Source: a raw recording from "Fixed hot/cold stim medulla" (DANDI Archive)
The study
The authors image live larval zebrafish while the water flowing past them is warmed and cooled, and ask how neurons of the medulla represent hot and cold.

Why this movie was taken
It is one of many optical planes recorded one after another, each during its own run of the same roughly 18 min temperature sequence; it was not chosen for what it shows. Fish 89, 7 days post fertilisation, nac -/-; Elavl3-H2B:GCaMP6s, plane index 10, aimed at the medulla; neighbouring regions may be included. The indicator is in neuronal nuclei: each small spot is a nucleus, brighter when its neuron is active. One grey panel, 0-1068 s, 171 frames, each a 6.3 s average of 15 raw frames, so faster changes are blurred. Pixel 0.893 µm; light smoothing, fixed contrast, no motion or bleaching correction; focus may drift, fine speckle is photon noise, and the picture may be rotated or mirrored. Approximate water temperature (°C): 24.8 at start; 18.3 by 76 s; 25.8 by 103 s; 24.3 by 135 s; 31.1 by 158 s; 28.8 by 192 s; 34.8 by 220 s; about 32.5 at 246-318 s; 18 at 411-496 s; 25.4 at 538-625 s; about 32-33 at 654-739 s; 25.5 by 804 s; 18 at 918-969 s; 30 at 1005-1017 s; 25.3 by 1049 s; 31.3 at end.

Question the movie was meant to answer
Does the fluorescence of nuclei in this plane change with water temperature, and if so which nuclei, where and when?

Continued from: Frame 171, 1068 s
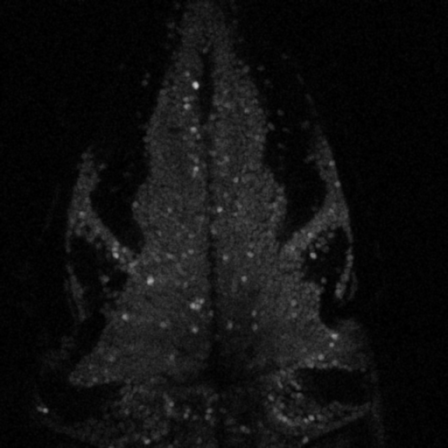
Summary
Known from other work, larval zebrafish thermoregulate through brain circuits, some of whose neurons combine thermal and motor signals (PMC12151342). Here, nuclear GCaMP reports activity slowly. In all three main coolings, neurons of the lateral hindbrain and wings brighten on both sides, followed about 10-15 s later by medullary neurons near the midline; all peak as cooling ends (69-75, 415-421 and 924-930 s). During the two long 18 °C holds they adapt: lateral nuclei fall to about a quarter of their peak gain by the end, and the rest drops sharply on rewarming, near 509 and 980 s. Cold therefore evokes a strong early response and a weaker sustained one. A separate wing response ends when cooling pauses at about 25 °C (804-848 s) and returns when cooling resumes, so falling temperature matters as well as cold. Heat leaves a sparse set, notably a tight pair near the presumed cerebellum that is active in both hot plateaus. Brief bursts at 220, 302, 779 and, weakly, 993 s probably accompany swimming.

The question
Yes for cooling, partly for heat. Cold recruitment in the lateral hindbrain and wings recurs three times (63-75, 402-415 and 905-924 s), with medullary, presumed cerebellar and midbrain nuclei joining; 459 s shows what persists in cold. An adjacent plane of the same fish repeats all three responses and the adaptation, and a second fish shows matching rises. The pair near the cerebellum (244-364 and 690-803 s) is the best heat-related candidate. A cluster beside the midline toward the midbrain brightens in several warmings, but is at least as bright in the cold hold and in steady heat, so it is not warming-specific. The brain slides by several micrometres and changes depth with each temperature step, most at 530-615 s and around 1000-1040 s, so single-cell comparisons across those times are unreliable. Regional assignments are inferred from anatomy.

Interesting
1. Cooling recruits neurons in sequence: wings and lateral hindbrain first, medullary rows later, in all three coolings (half-rise about 52 and 61 s; 376 and 392 s; 897 and 908 s). This could reflect different thresholds, slower integration or a relay. Confidence is moderate to good. Activity at the medulla's tapering end, early in the two coolings from heat, is less secure because the tip also moves into view. Test with faster volumetric imaging, varied cooling rates and ablation of lateral cells.

2. Synchronous bursts have different triggers. Those at 220 s (peak heat) and 993 s (fast warming) coincide with bursts in two other planes of this fish, so heating probably evokes them; that at 779 s does not and is probably self-generated. It ends by 785 s while cooling continues. Confidence is moderate, because movement is inferred from smearing. Record tail motor nerves in paralysed fish: a command signal should survive, whereas movement feedback should disappear.

3. A midline neuron switches on 50-75 s into steady cold in both holds (484 and 942-967 s), beside one that starts during cooling; both outlast most cold activity. They could integrate cold input. Confidence is low to moderate, since there are only two episodes. Vary hold duration over many repeats, using a faster indicator.

